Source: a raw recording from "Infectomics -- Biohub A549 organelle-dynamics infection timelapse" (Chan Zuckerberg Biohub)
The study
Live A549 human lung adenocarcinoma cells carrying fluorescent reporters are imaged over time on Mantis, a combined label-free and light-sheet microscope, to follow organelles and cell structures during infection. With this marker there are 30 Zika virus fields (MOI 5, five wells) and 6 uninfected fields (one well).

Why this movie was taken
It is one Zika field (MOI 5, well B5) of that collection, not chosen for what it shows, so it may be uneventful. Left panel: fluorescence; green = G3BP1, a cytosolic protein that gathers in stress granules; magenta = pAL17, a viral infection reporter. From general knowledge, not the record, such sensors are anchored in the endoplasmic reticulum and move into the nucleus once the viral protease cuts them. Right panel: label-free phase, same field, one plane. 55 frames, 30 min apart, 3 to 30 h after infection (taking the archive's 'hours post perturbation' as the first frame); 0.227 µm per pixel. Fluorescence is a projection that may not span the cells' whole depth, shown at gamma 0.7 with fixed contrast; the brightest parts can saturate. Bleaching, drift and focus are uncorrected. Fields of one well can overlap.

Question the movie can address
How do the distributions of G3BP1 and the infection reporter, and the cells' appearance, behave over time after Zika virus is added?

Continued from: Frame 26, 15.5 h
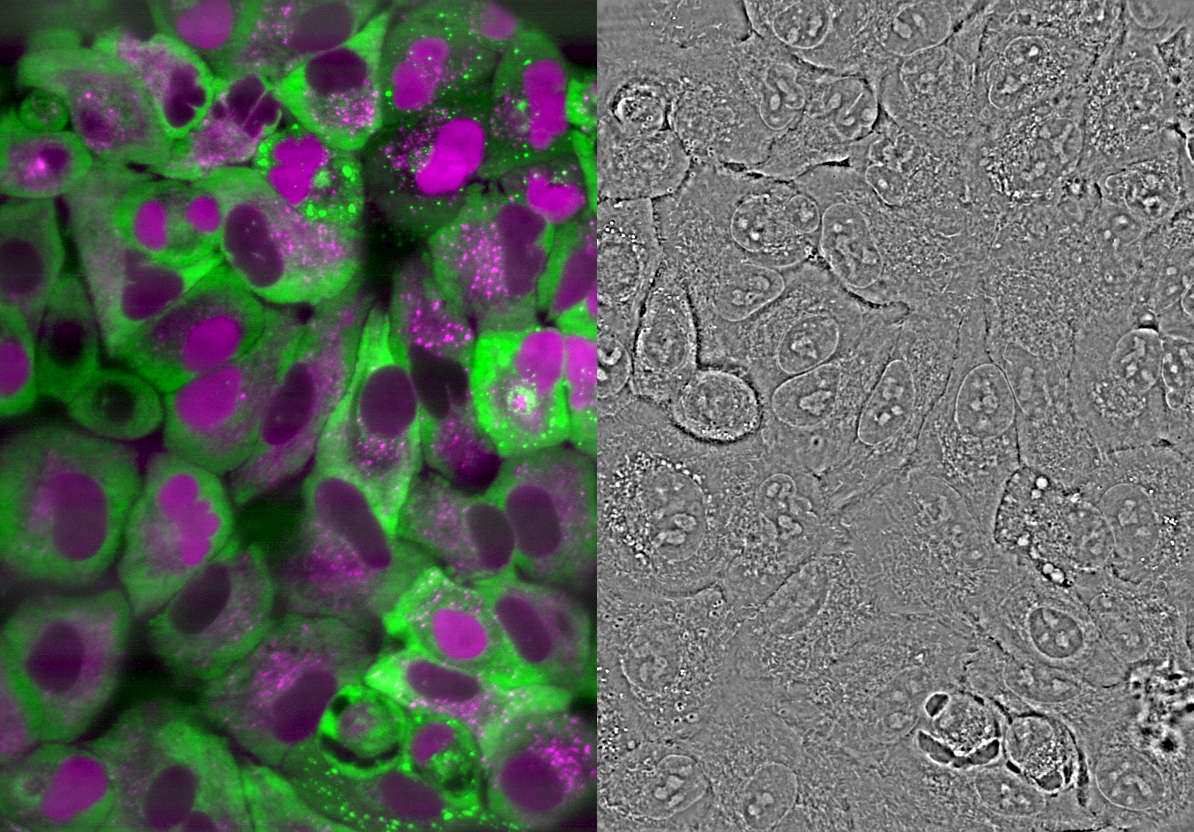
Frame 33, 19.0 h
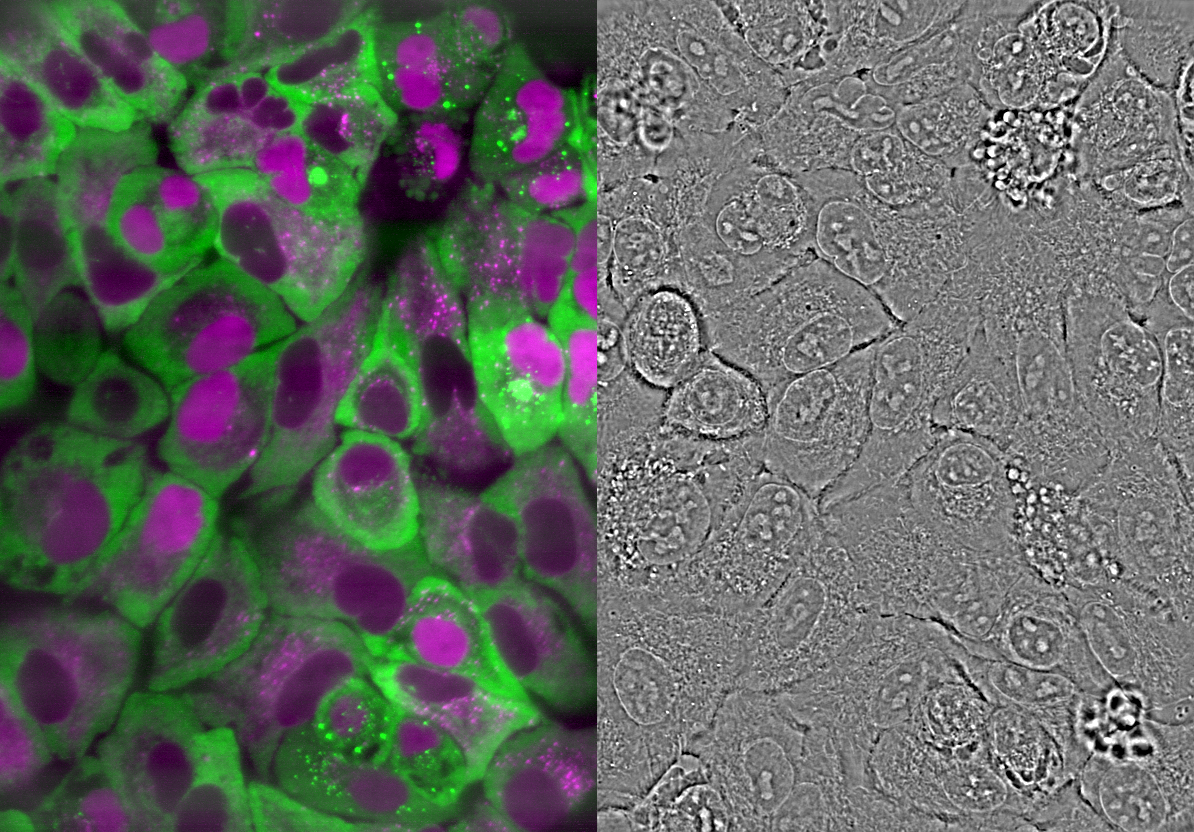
Stress-granule assembly proves reversible in infected-looking cells. In the pair of touching reporter-positive nuclei left of centre, the lower cell condenses G3BP1 abruptly by 16.0 h, keeps granules through 17.5 h, and has dispersed them by 18.0 h while its nuclear pAL17 stays high. Disassembly within one frame suggests that eIF2α dephosphorylation has freed translation, or that the virus takes granules apart, as a related flavivirus does by recruiting the VCP ATPase (PMC8857493). In the upper-middle cell with the lobed nucleus, scattered granules give way to one compact juxtanuclear body by 18.0 h; fusion could explain it, or gathering at replication sites, where G3BP1 overlaps viral double-stranded RNA in other Zika-infected cells (PMC6613768). The strong G3BP1 expresser at the right keeps a similar patch.

The large central cell, one of the first two with convincing import, dies abruptly some 10 h later: intact at 18.5 h, by 19.0 h it has a shrunken nucleus, a depleted cytoplasm and blebs in phase. This fits virus-induced death.

Two cells with dark nuclei still divide, one near the top by 16.5 h and one in the middle by 18.5 h, so cells without detectable protease activity keep cycling. The earlier blebbing cell still blebs in many frames, its nucleus dark and intact.

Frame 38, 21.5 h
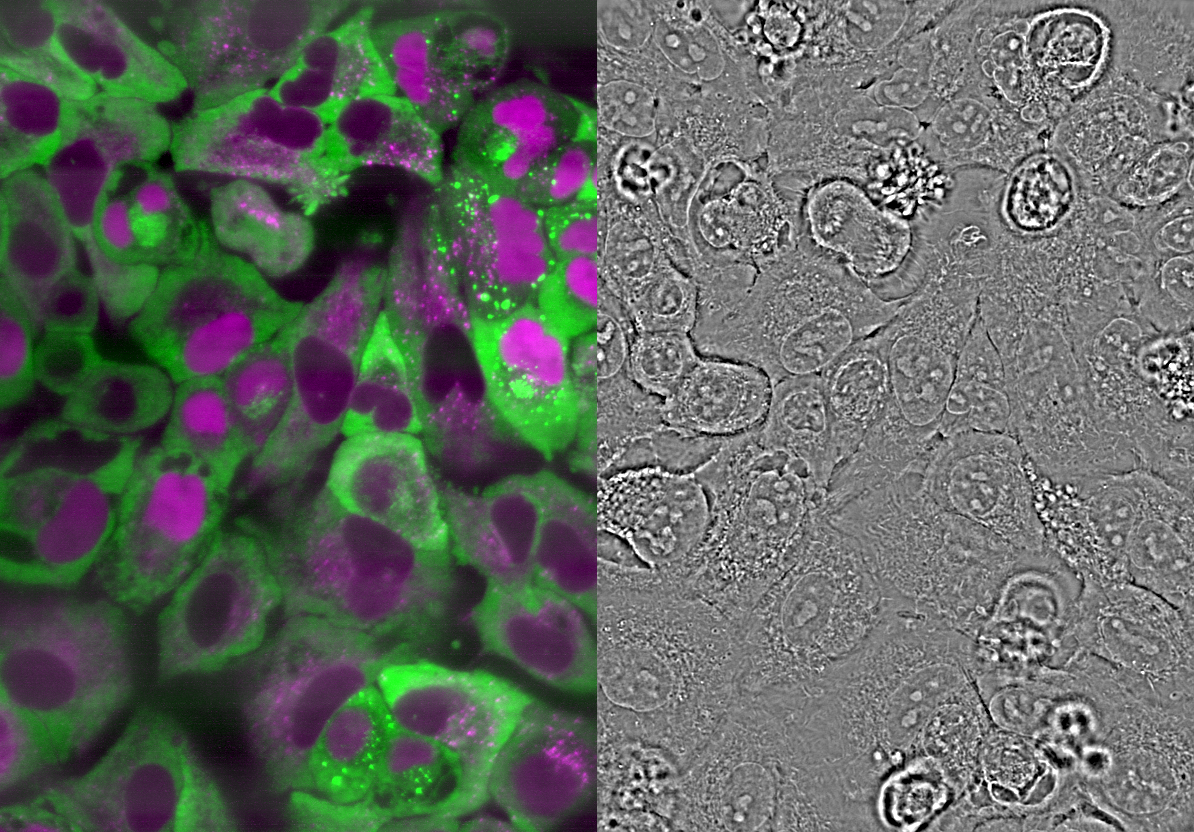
Viral protease activity does not necessarily block the cell cycle. The lower cell of the touching reporter-positive pair, which had dispersed its granules, loses nuclear confinement of pAL17 by 19.5 h, rounds with a chromosome plate at 20.0 h and has divided by 20.5 h. Both daughters regain nuclear reporter by 21.0 h, consistent with re-import of already cleaved fragment; cell-cycle arrest is therefore not universal among infected-looking cells. A small dark-nucleus cell at the left divides by 19.5 h, and the dark-nucleus cell above the pair enters mitosis at 21.0 h.

Other cells die. The granule-bearing lower-edge cell, whose nucleus never brightened clearly, is refractile debris by 19.5 h. The lower cell with a compact bright nucleus is intact at 19.5 h, loses its nuclear signal by 20.0 h while phase shows a swollen outline, and is debris by 20.5 h, suggesting rupture. The lobed-nucleus cell with the juxtanuclear G3BP1 body collapses between 20.5 and 21.0 h. Viral killing is likely but unproven.

The right-hand cell's nucleus brightens steadily from about 17 h, yet its stress granules appear abruptly at 21.0 h, so condensation can lag import by hours. The binucleate-looking cell at upper left gains a juxtanuclear G3BP1 patch as vacuoles swell around it.

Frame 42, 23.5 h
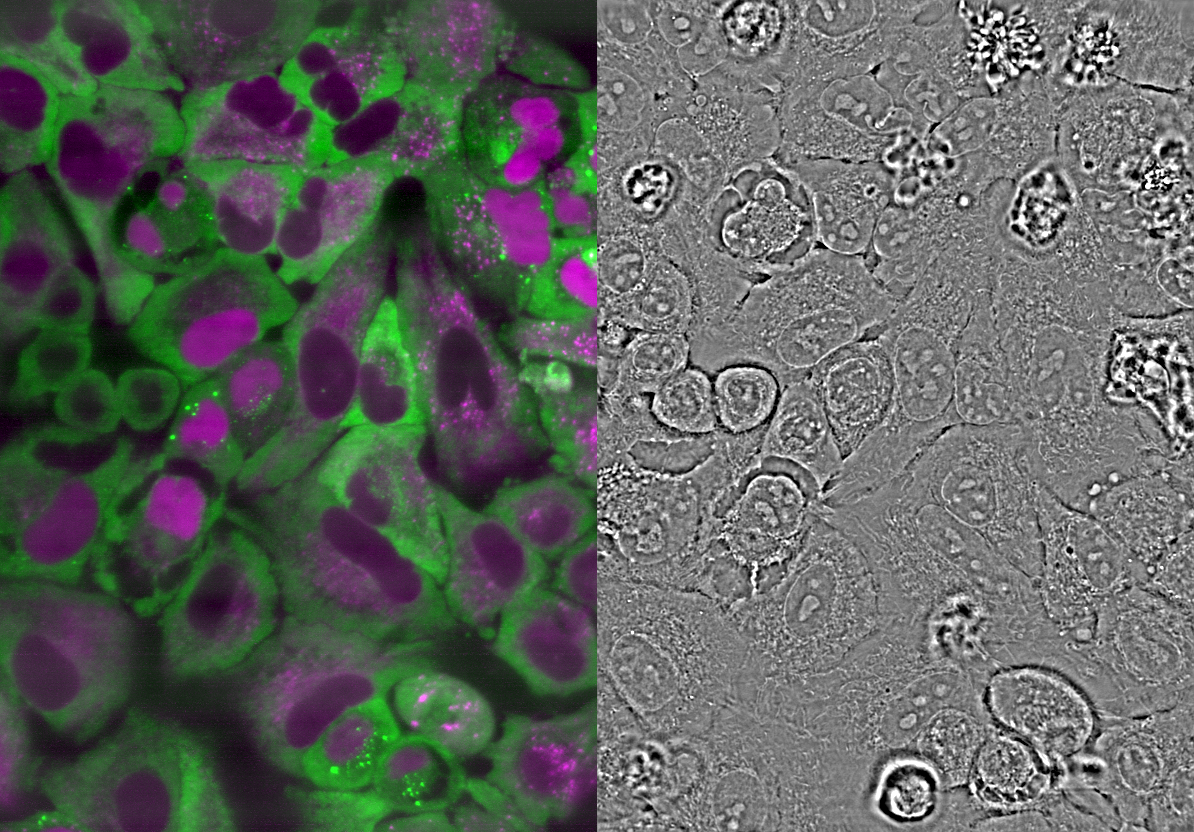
Infected-looking cells keep dying while others divide. Between 21.5 and 22.0 h, the strong G3BP1 expresser at the right and two adjoining reporter-positive cells at the top, one long swollen around vacuoles, collapse into blebbed remnants without nuclear pAL17, suggesting rupture, probably virus-driven. The small upper-right cell that had formed granules by 10.0 h follows by 23.0 h. In the vacuolated binucleate-looking cell at upper left, the juxtanuclear G3BP1 patch gives way to scattered fine granules by 23.5 h, so this pool rearranges rather than simply dispersing. A reporter-bright cell at left also retracts around large vacuoles, its nucleus still bright.

Stress granules turn over in living cells. Both recent reporter-positive daughters hold granules by 22.0 h, large in the brighter one and fine in its sister, and keep fewer later. The right-hand cell retains granules until 23.0 h but has nearly cleared them by 23.5 h, so disassembly can take under an hour.

The dark-nucleus mitotic cell divides by 22.0 h; its daughters' lobed nuclei may reflect uneven nuclear reassembly, but such shapes are common in uninfected fields. The small left cell that had transient granules at 12.5 h divides by 22.5 h, so that stress was survivable. A strong G3BP1 expresser at the lower edge rounds with its nuclear boundary lost, probably entering mitosis.

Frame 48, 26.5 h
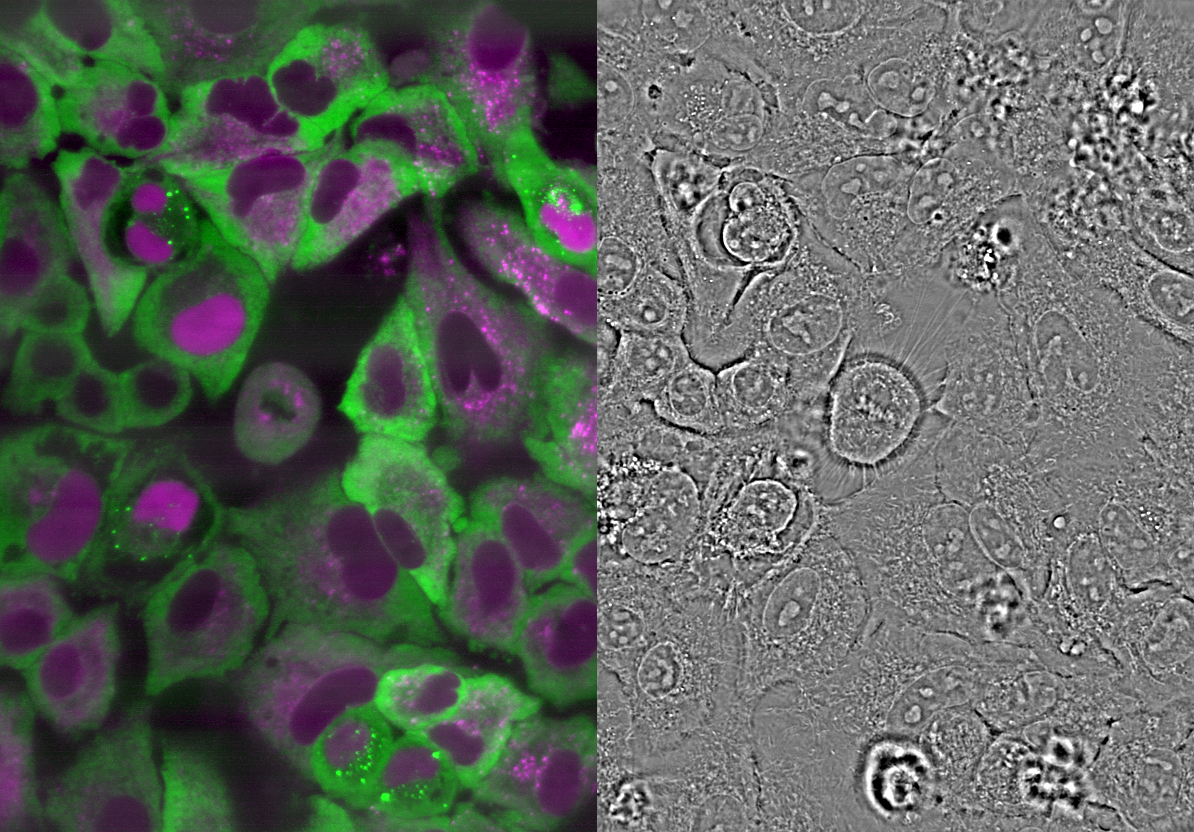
Reporter-positive cells keep dying, while cells with dark nuclei cycle on and gain ground in the sheet. Two neighbours at the upper right with very bright pAL17 nuclei collapse in succession. The lower, which had just cleared its granules, has lost its nuclear signal by 24.0 h, so granule clearance did not mean recovery; the upper has shrunk by then and is debris by 25.0 h, consistent with loss of membrane integrity. The two daughters of the reporter-positive cell follow: still granular at 24.0 h, they fade by 24.5 h, one nucleus condensing, and are refractile remnants at 25.0 h. Their mother's division was completed, but neither daughter lived more than about 4 h. The undivided cell touching them stays spread, its nucleus bright and G3BP1 diffuse.

Collapse is not inevitable so far. The vacuolated left cell carries G3BP1 granules from 24.0 h, re-spreads by 25.5 h and retracts again by 26.5 h. The binucleate-looking cell survives with granules and vacuoles. The two daughters of the 6.0 h division, at the lower edge, keep granules throughout.

The strong lower-edge expresser divides by 24.0 h, confirming mitosis. One left-hand cell rounds at 25.0 h and is two daughters by 25.5 h, and at 26.5 h the central dark-nucleus cell rounds around a chromosome plate, trailing retraction fibres.

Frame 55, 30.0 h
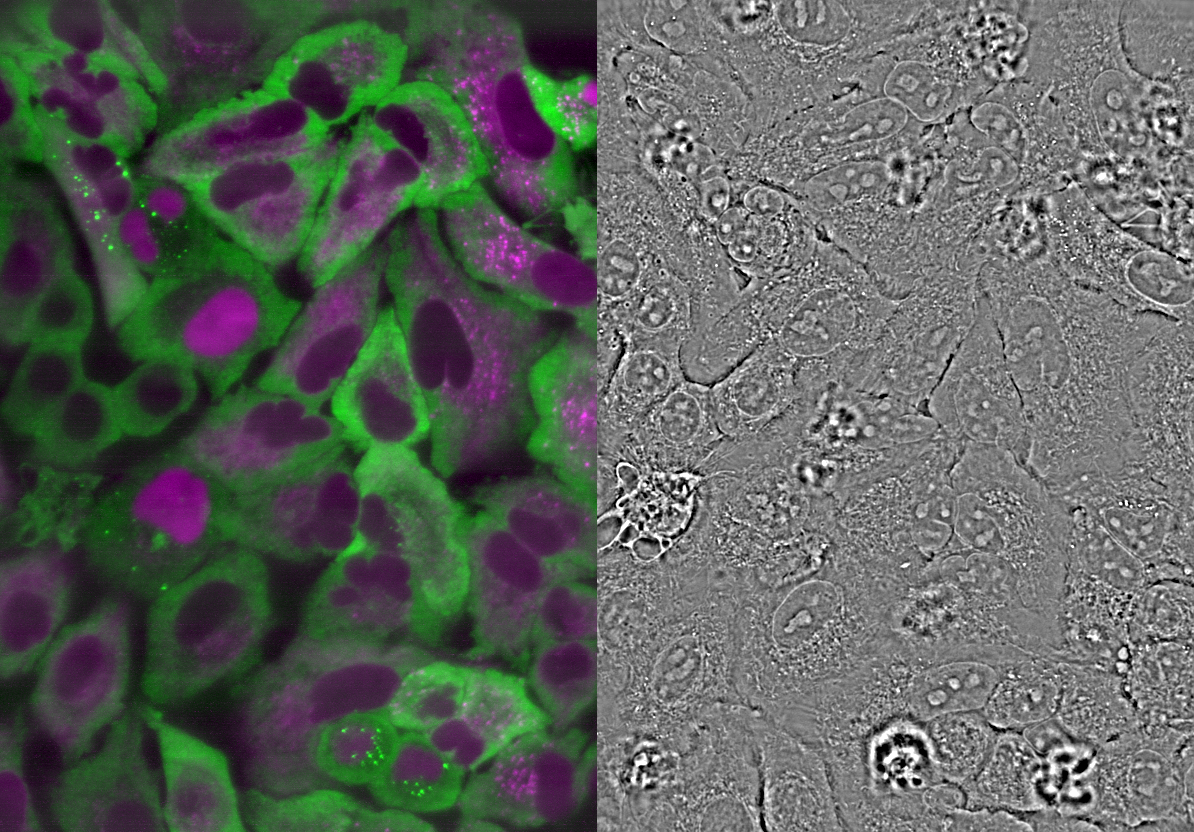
Cells without detectable protease activity continue to repopulate the sheet, while reporter-positive cells follow different fates. The central metaphase cell has two daughters with re-formed nuclei by 27.0 h, and they spread into the gap beneath the upper group by 29.0 h. The broad dark-nucleus cell below retracts and loses its nuclear boundary at 28.0 h, then is two daughters by 28.5 h. Lobed nuclei in both sets of daughters need not mean faulty segregation: the broad cell's nucleus was already two-lobed before mitosis, and uninfected fields hold many such nuclei.

At the left, a large cell with modestly raised nuclear pAL17 fades by 29.5 h and is a blebbed G3BP1 remnant without nuclear reporter at 30.0 h, probably ruptured. At the right edge, a strong G3BP1 expresser with a bright nucleus and granules loses both by 29.5 h, leaving a ragged remnant partly out of view. The rounded left neighbour instead flattens by 29.5 h with its nucleus still bright and only a few granules, so rounding was reversible. The reporter-bright cell above it stays spread with diffuse G3BP1, the lower-edge pair retains granules, and new ones appear at 29.5 h beside the binucleate-looking cell. Protease activity, granule assembly and death are therefore loosely coupled here. Two uninfected fields show no comparable import, granules or debris through 30 h, so infection is the likely cause overall, though not proven for any one cell.

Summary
Zika genomes are translated and replicated at ER membranes; pAL17 probably reports the resulting viral protease by entering the nucleus once cut. G3BP1 condenses with stalled mRNA into stress granules. From 3 to 8 h, G3BP1 stayed diffuse, pAL17 stayed mainly perinuclear and cells divided. Nuclear pAL17 began rising near 7 h and was convincing by 9.5 h in a central cell and a lower right edge cell, then in a scattered subset: roughly a third to a half of measurable nuclei exceeded twice their surroundings between 14 and 21.5 h. Granules appeared from 10.0 h, sometimes hours after import, sometimes with little import. They dispersed in some cells by 18.0 and 23.5 h, while a lower-edge pair still had them at 30 h. Reporter-positive cells collapsed from about 14 h, most often between 19 and 25 h, losing nuclear pAL17, consistent with membrane rupture; a few first swelled around vacuoles. Cells with dark nuclei kept dividing to about 28.5 h and spread into gaps, so the sheet at 30 h contains few bright nuclei (4 of 30): positive cells were lost and replaced, rather than infection visibly sweeping the field.

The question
The movie answers this partly. It clearly shows how the distributions change: diffuse G3BP1 and perinuclear pAL17 (3.0–7.0 h), nuclear reporter with granules in some cells (12.5 h), large granules, juxtanuclear G3BP1 bodies and debris (21.5 h), and a mostly dark-nucleus sheet with a few positive survivors (30.0 h). Import, condensation and death are only loosely coupled: some positive cells never showed obvious granules, some granule-bearing cells survived to the end, and one granule-bearing cell without clear import died by 19.5 h. Two uninfected fields show no sustained import, granules or accumulating debris, and a field from another infected well repeats all three, so Zika is the likely cause. Single cells remain uncertain, since infection is not independently stained and dark nuclei do not prove absence of virus. Division, reversible blebbing and lobed nuclei are not evidence of infection. Movement, projection depth and possible bleaching also limit intensity comparisons.

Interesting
First, a reporter-positive cell cleared its granules by 18.0 h and divided by 20.5 h; both daughters regained nuclear reporter, formed granules and collapsed by 25.0 h. Infection may permit mitosis without survival. I am fairly sure of the lineage, which can be followed in every frame, less sure that virus killed them. Track nuclei with a histone marker at 5 min intervals, then stain for NS3 or viral RNA.

Second, G3BP1 gathered into compact bodies beside some reporter-bright nuclei (18.0–21.5 h), and several of those cells later collapsed. These could be fused granules, protein aggregates, or G3BP1 at replication sites, where it overlaps double-stranded RNA in other Zika-infected cells (PMC6613768). Their presence is clear, their identity unknown. Test with dsRNA, NS3, eIF3 and ER co-staining, and with 1,6-hexanediol or cycloheximide.

Third, dark-nucleus cells came to dominate despite MOI 5. They may be uninfected, interferon-protected, or infected with a poorly responding reporter. One formed granules for a single frame at 12.5 h and divided 10 h later; signals from infected neighbours can induce such granules with another virus (PMC8976915). The trend is fairly clear in this field, its cause speculative. Stain for envelope protein and IFIT1 at 30 h, and repeat with the JAK inhibitor ruxolitinib.

